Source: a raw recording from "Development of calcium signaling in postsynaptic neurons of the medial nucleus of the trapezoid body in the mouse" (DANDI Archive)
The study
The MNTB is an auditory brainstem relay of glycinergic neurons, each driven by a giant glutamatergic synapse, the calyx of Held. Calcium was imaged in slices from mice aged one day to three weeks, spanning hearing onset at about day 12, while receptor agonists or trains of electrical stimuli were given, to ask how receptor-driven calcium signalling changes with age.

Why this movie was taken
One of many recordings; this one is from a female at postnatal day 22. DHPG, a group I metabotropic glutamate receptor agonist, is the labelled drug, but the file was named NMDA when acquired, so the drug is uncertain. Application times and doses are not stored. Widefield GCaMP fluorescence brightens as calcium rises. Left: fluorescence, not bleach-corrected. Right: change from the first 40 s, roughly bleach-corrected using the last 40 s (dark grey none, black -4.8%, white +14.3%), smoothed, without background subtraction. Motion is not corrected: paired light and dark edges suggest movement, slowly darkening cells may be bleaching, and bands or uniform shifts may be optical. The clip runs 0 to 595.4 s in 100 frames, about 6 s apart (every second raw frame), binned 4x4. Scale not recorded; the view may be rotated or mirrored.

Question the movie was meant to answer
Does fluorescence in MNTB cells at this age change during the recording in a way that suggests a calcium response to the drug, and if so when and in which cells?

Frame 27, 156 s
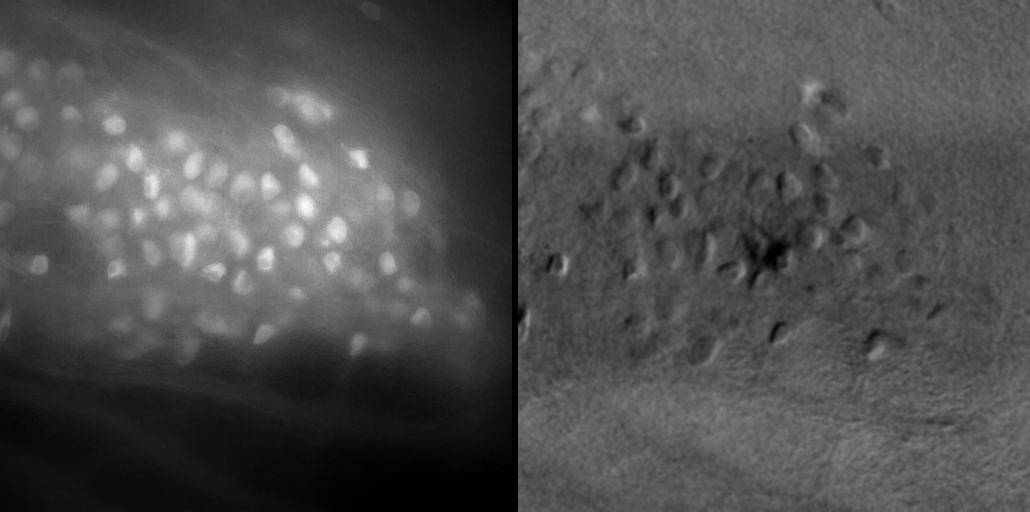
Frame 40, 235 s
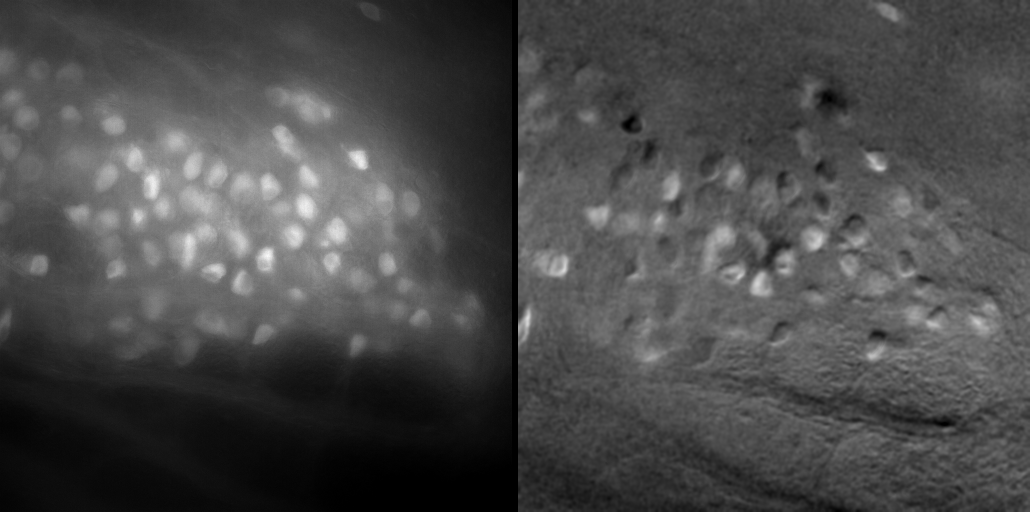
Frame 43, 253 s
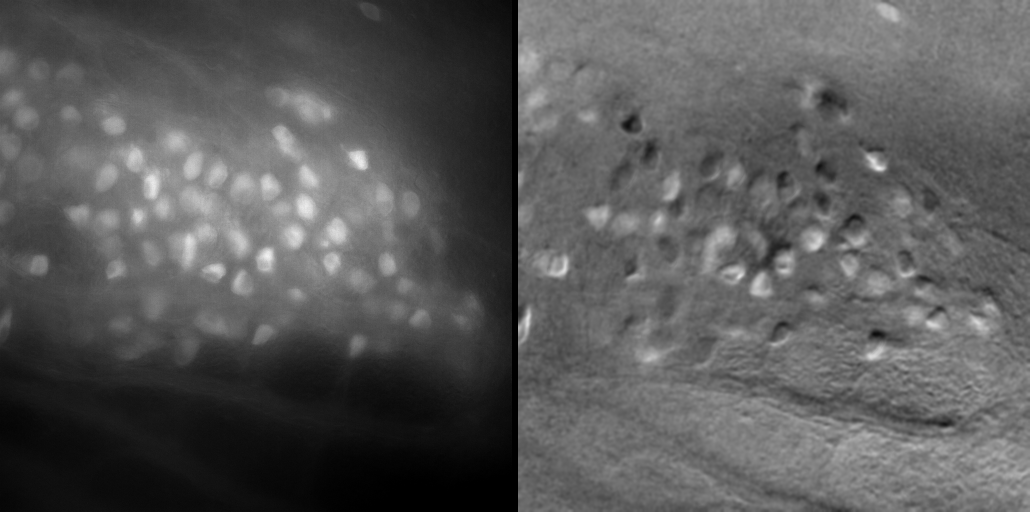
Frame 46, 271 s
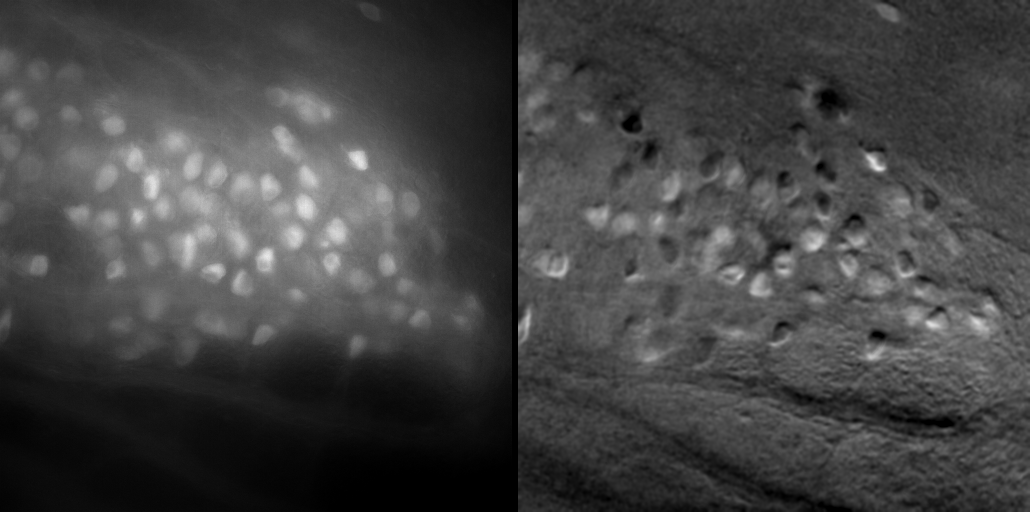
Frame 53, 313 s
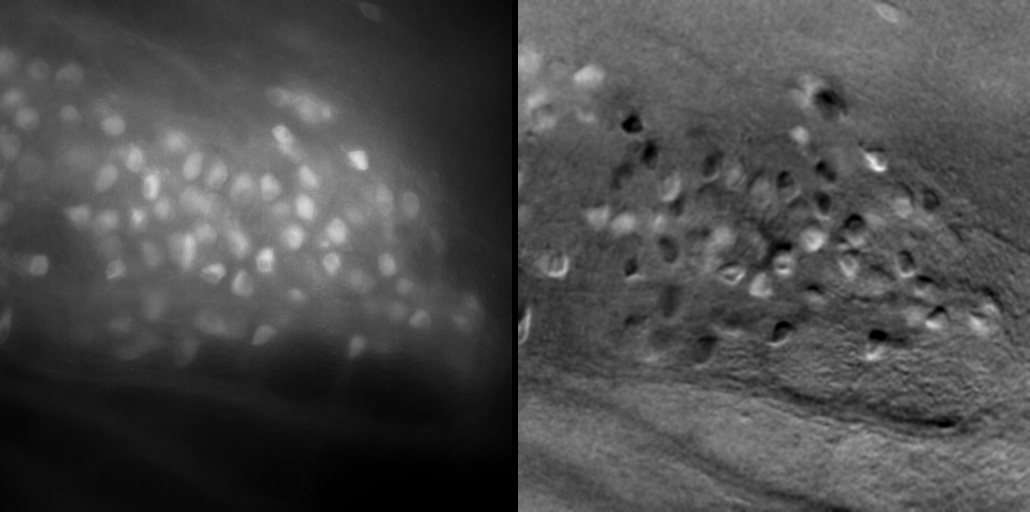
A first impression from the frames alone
Mosaic, near-synchronous soma rise near 200 s in a nucleus that otherwise stays silent. Seen: at 198-235 s a minority of somata lighten across the cell body while immediate neighbours stay unchanged or darken, and many stay lighter to 271 s before sagging. By the notes, 26 of 68 measurable somata rose, and the shift near 120 s raised none. Known: group I mGluRs release store calcium through Gq and IP3, while NMDA receptors admit it. Inference: at P22 a minority of principal neurons may keep agonist-sensitive calcium signalling, so maturation could silence the response cell by cell and not scale it down evenly. Tissue creep beginning at the same time leaves a focus contribution open.

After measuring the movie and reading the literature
Some older auditory neurons still brighten together
In one brain slice from a three-week-old mouse, 21 of 63 measured neurons of a hearing relay brightened together about 200 s into a drug recording while the rest did not, at an age when the published average response is nearly absent.

What could not be tested comes first: there is no calcium-insensitive channel, vehicle run, drug log or blocker for this slice, and the near-synchronous mosaic repeats in 0 of 5 other movies opened.

Mature MNTB neurons are reported to have almost lost their calcium response to group I mGluR agonists. In this P22 slice, 21 of 63 in-focus somata brighten by over 1% of local level shortly before or after 200 s (half-rise IQR 200-215 s), peak near 240 s and fade, while intermingled neighbours only fade. Noise is about 0.1%; the same test gives 0 of 102 at an earlier lag and 1 of 102 at a later one. The effect is small: without subtraction or detrending only about 6 of 63 exceed 1%, and the count varies from 27 to 8 with threshold.

Tissue creep begins almost together with the rise. Against it as the cause, the change fills somata, edges do not sharpen, and responders are ordinary in baseline sharpness and brightness. The rise slightly precedes measured lateral movement. In favour of some focus part, the jump near 515 s lowered 20 of 63 by over 1%, most in responders (r=-0.35), though it raised none; contrast in the first seconds also differed by a similar amount in some cells. Depth movement was not measured.

That the agonist caused the event is inferred from synchrony, timing and reversal in a drug run. Which agonist is uncertain, and the mechanism is untested.

The other P21 recording has 5 of 20 risers at scattered times, but that measure gives 19 of 85 in a weak P7 movie, so it is not support. All measured somata rose in two of four P7 movies, little in the other two. Age comparison is therefore open.

The nearest paper opened, the source PMC13679670, reports the mean decline (9.3% at P7, 1.7% at P21), averages 8-12 chosen cells and says percentage changes varied little. Averaging ten random somata here gives a detrended peak of 0.3-1.4%, so averaging would hide the mosaic. It also notes, citing Peng 2020, DHPG-evoked spikes in 2 of 10 cells at 2-3 weeks: minority recruitment is already known in kind, and could produce this mosaic without surviving store release. What is left as new is an imaged count in one P22 slice. The observation is confirmed; cell-by-cell developmental silencing is permitted, not shown. More P21 slices with a log, vehicle, tdTomato as focus control and blockers would decide.

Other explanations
1) Focus/tissue creep, about 10%: for - onset nearly coincides, and the 515 s jump changed contrast by over 1% in 20/63 (downward); against - soma-filling, no sharpness change, small lead, no upward change in other movements. 2) NMDA instead of DHPG, about 30%: for - acquisition name; published P21 means 2.7% and 1.7% do not separate them; against - archive relabelled it DHPG. 3) Spiking or calyceal release in a minority, about 50% within the drug reading: for - 2/10 cells spike; against - nothing measured. 4) Depth, drug access or cell damage, about 15%: against - interleaved, equal sharpness and brightness; viability untested. 5) Graded response cut by a threshold: not excluded, count runs 27 to 8 of 63 by threshold. 6) Spontaneous or solution-exchange event, about 15%: no vehicle.

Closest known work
PMC13679670 (opened): nearest. Same preparation, age and agonist and the same weak mean, with minority DHPG spiking (2/10) mentioned; differs in averaging selected cells, stating low variation between cells, and not giving a P21 responding fraction. Left as new: the imaged count, 21 of 63 in one slice. PMC7480246 (Peng 2020; requested, not in the open collection, not read): known only through the source, group I mGluRs enhance spontaneous glutamate release. PMC6672924 (Kushmerick 2004; requested, not available): through the source, postsynaptic mGluR1 in rat MNTB. PMC2322873 (Ene, Kalmbach and Kandler 2007; not opened): through the source, LSO mGluR responses mostly absent by P17-P19. Ten searches found no per-cell calcium mosaic in mature MNTB.

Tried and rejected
Motion/focus as main cause: rejected by centre/rim/ring, sharpness and other movements, not excluded for depth. Optical bands: removed by local subtraction; no rise at the earlier lag. Predictors (brightness, size, sharpness, location): none. Wash-in gradient: weak (r=0.33 with y, -0.10 with x). Gamma direction: fraction above 1% detrended 0.33 or 0.29. Processing: I used the left, non-normalised panel, so the baseline division and bleaching correction of the right panel did not make the mosaic; one-in-two frame excerpting and 4x4 binning cannot make single somata rise, though they limit timing to 6 s; saturation was 0.2% of pixels in frame 1 and none in frames 51 and 100. Widefield projection mixes depths and could hide responses in blurred cells or make P7 look uniform. Local subtraction fails in dense P7 113 (2/16 above 1% against 100% raw). Detrended P7 302 rejected as extrapolation artefact.

